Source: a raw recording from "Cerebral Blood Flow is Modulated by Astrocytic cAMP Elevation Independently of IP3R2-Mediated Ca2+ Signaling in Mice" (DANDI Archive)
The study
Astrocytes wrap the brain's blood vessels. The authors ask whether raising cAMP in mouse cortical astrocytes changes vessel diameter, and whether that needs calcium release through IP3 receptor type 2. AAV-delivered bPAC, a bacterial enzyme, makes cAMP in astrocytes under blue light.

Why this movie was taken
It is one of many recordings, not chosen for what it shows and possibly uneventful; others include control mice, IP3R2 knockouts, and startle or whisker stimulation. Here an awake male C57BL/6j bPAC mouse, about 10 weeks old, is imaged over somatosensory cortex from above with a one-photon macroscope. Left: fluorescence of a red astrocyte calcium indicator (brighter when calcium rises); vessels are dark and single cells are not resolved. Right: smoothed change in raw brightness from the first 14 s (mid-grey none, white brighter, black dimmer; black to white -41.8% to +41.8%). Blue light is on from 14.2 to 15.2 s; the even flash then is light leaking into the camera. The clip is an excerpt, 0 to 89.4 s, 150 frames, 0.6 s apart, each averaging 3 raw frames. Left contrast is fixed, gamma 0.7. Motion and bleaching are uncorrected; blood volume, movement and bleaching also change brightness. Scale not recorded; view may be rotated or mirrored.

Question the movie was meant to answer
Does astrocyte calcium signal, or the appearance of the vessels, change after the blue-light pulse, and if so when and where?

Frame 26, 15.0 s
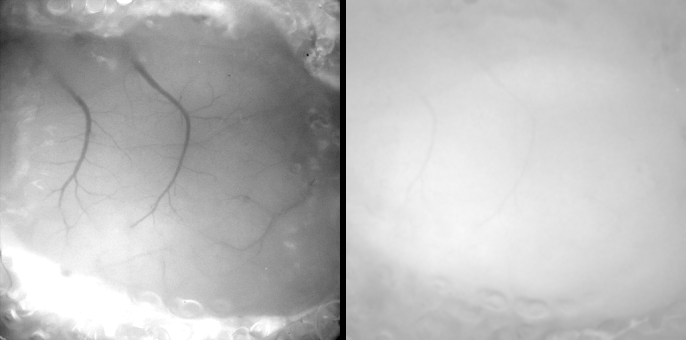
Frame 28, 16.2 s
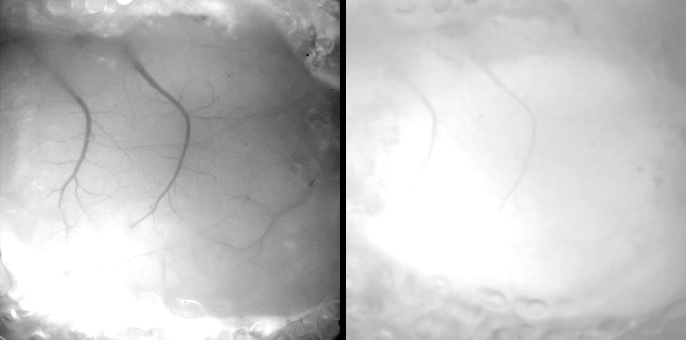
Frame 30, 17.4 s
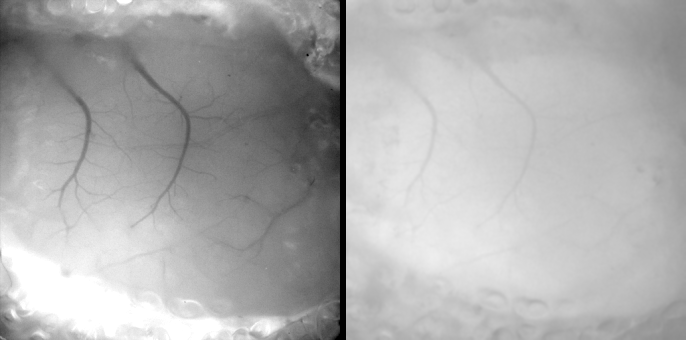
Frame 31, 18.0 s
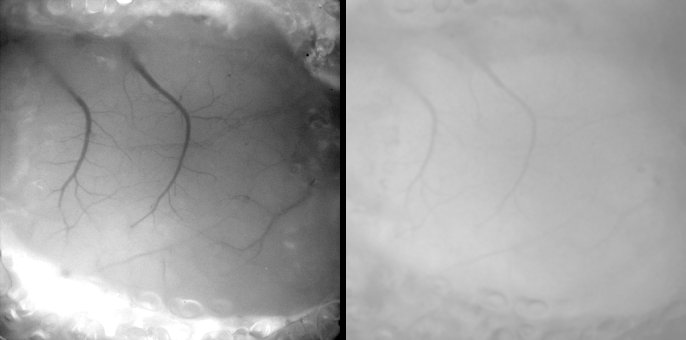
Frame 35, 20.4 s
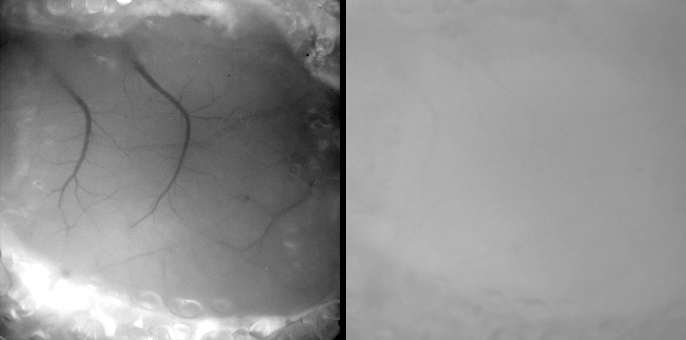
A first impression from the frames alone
Thin vessels darken transiently about two seconds after the calcium peak while the tissue is dimming. Frames: in the close-up of the change map, the thin crossing vessels are sharper dark lines at 18.0 s than at 17.4 s although the tissue around them has lost gain; they are almost gone by 20.4 s. Knowledge: a tissue-only gain over indicator-free blood should make vessel lines fade together with the tissue signal. Inference: these possibly arterial vessels may briefly hold more blood, a short dilation-like response to astrocyte cAMP or calcium. The notes report a similar lag of the long lower vessel in two other recordings of this mouse. Focus change could also sharpen them, and vessel type and flow are unknown.

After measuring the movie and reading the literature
Some pale, probably arterial vessels darken after light
After a flash of blue light on a mouse's brain surface, two of four pale vessel stretches that are probably small arteries briefly darken more than the fading tissue glow can explain, perhaps because they hold more blood; this recording cannot tell whether the engineered astrocytes, a startle or a chance fluctuation caused it.

The boldest claim I keep is narrow: in this movie 2 of 4 pale vessel paths darken after the blue pulse more than thin veins do, and more than they do themselves later in the excerpt. What spoke against more comes first. The crossing vessel's late peak depends on how its flanks are measured. Some veins also peak at frame 31, so the two-second lag is not special to pale vessels. Merely beating a later maximum is something veins do in 7 of 26 cases.

Most vessel lines behave as dark objects under a changing glow. Calcium brightening peaks at 16.2 s and fades over seconds, and trunks, branches and a fixed speck gain and lose contrast with it. Two pale vessels stand out. The thin vertical one reaches 115% above baseline contrast at 18.0 s, with the trunks near 30%; the lower-left long one reaches 84%. Motion and sharpening do not explain it. The branches below the smaller trunk, named by the first reader, simply track the trunks.

By size, a rise of at least 25% over thin veins occurs in 8 of 18 pale paths across five bPAC movies from three mice, in 0 of 26 thin veins, and in 0 of 3 pale paths of the one control. That threshold was chosen after the data, the vessel types are my judgement, and the control lacks the calcium flash. In 4 of the 8, later unprompted events are larger.

What is seen is contrast. That the vessels are arteries, that they widen, and why, are untested. No width change was measurable here, though one pale vessel in another mouse is 11% wider in the fit. A calcium glow that fades faster over arteries remains a live rival, but contrast also rises with no calcium flash, for example near 73 s in rec_16130123.

Processing matters. Averaging three frames limits timing to 0.6 s. Shrinking the image makes these vessels about two to three pixels wide, so a widening may show only as darkness. Clipping hid one vessel's onset and exaggerated the late sharpening in the change map. The excerpt, 450 of 1600 raw frames, limits the later comparison. None of these makes the unclipped vertical vessel darken alone.

The nearest paper opened, PMC10487464, found that pial arterioles dilate within seconds of a blue LED even in control mice, probably because the animals see it. The source paper's title is about blood flow and astrocyte cAMP, its text unread. This is ordinary and of low interest.

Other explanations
1. Local calcium glow: indicator over or around arteries fades faster than in the flanks, changing contrast with no change in diameter. About 22%. For: A2 gains no contrast at the calcium peak with local flanks, and no width change. Against: in rec_16130123, frames 121-123, A1 is up 44, 52, 29% and A3 36, 49, 59% with veins at 1-4% and tissue at 0.96-0.98 of baseline, so contrast can rise with no calcium flash.
2. Gain change alone. About 12%. Explains trunks, venous branches and the fixed speck. A dim vessel under more local glow could gain more, and the vein-fitted model under-corrects at frame 31. Against: 0 of 26 thin veins, many equally thin, reach 25%.
3. Focus or lateral motion. About 5%. Shift at most 0.1 px, speck and texture unchanged; small local depth shifts not excluded.
4. Display clipping, averaging or excerpting. About 6%. Clipping hides A1 at frames 27-29 and exaggerates the late sharpening near A1 and V2. It cannot make A3, whose flanks were unclipped.
Rival for cause, not for dilation: spontaneous or startle-driven arterial dilation. Larger unprompted events occur in 4 of the 8 vessels, and control mice dilate to a blue LED. Not separable here.

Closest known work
Nearest opened: PMC10487464 (passages read). Same: awake mice, thinned skull over somatosensory cortex, one-photon macroscope, blue LED, pial arterioles. It reports modest dilation within several seconds, in control C57BL/6 mice too (17.9 ± 1.2%, 14 arterioles, 5 mice), attributed to seeing the light and startle, and says a direct light effect cannot be excluded. Differs: Gq receptor instead of bPAC, 3 s light, labelled plasma giving a true diameter. Left as new: only that some vessels show it as dark lines in a calcium recording of bPAC mice.
PMC4468581 (passages read). Same: blue light on astrocytes raises blood flow fast (onset 0.7 ± 0.7 s) with vasodilation. Differs: ChR2, anaesthesia, laser speckle.
PMC11931294 (passages read). Same: arteries and veins respond differently in awake mice, with spontaneous locomotion. Differs: haemoglobin imaging, no optogenetics.
PMC9780254 (not opened; abstract opening seen). Astrocyte calcium and sustained arteriole dilation in awake mice. Differs: sensory stimulation.
PMC7556878 (not opened; abstract opening seen). Locomotion drives arterial dilation in awake mice. Differs: no light on astrocytes.

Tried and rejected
Motion (at most 0.1 px). Focus (speck and texture unchanged at frame 31; output cut off, coarser bands not read). Displaced-path null (60 paths, excludes noise only). Vein-fitted gain model (under-corrects at frame 31 in veins, so not relied on; other4 rows cut off). Width fits (stable for A1, A3, veins, trunks; unusable for A2 and A2b). Class mean of pale minus veins, fr 25-44 against later maximum: main 62 against 31%, others 35/46, 41/50, 19/19, 14/19, control 8/8%, so only main exceeds. Per-vessel test against veins left out one at a time: replaces the earlier class claim. "Exceeds later maximum" passes in 7 of 26 veins and 6 of 18 pale paths, so rejected as a criterion.

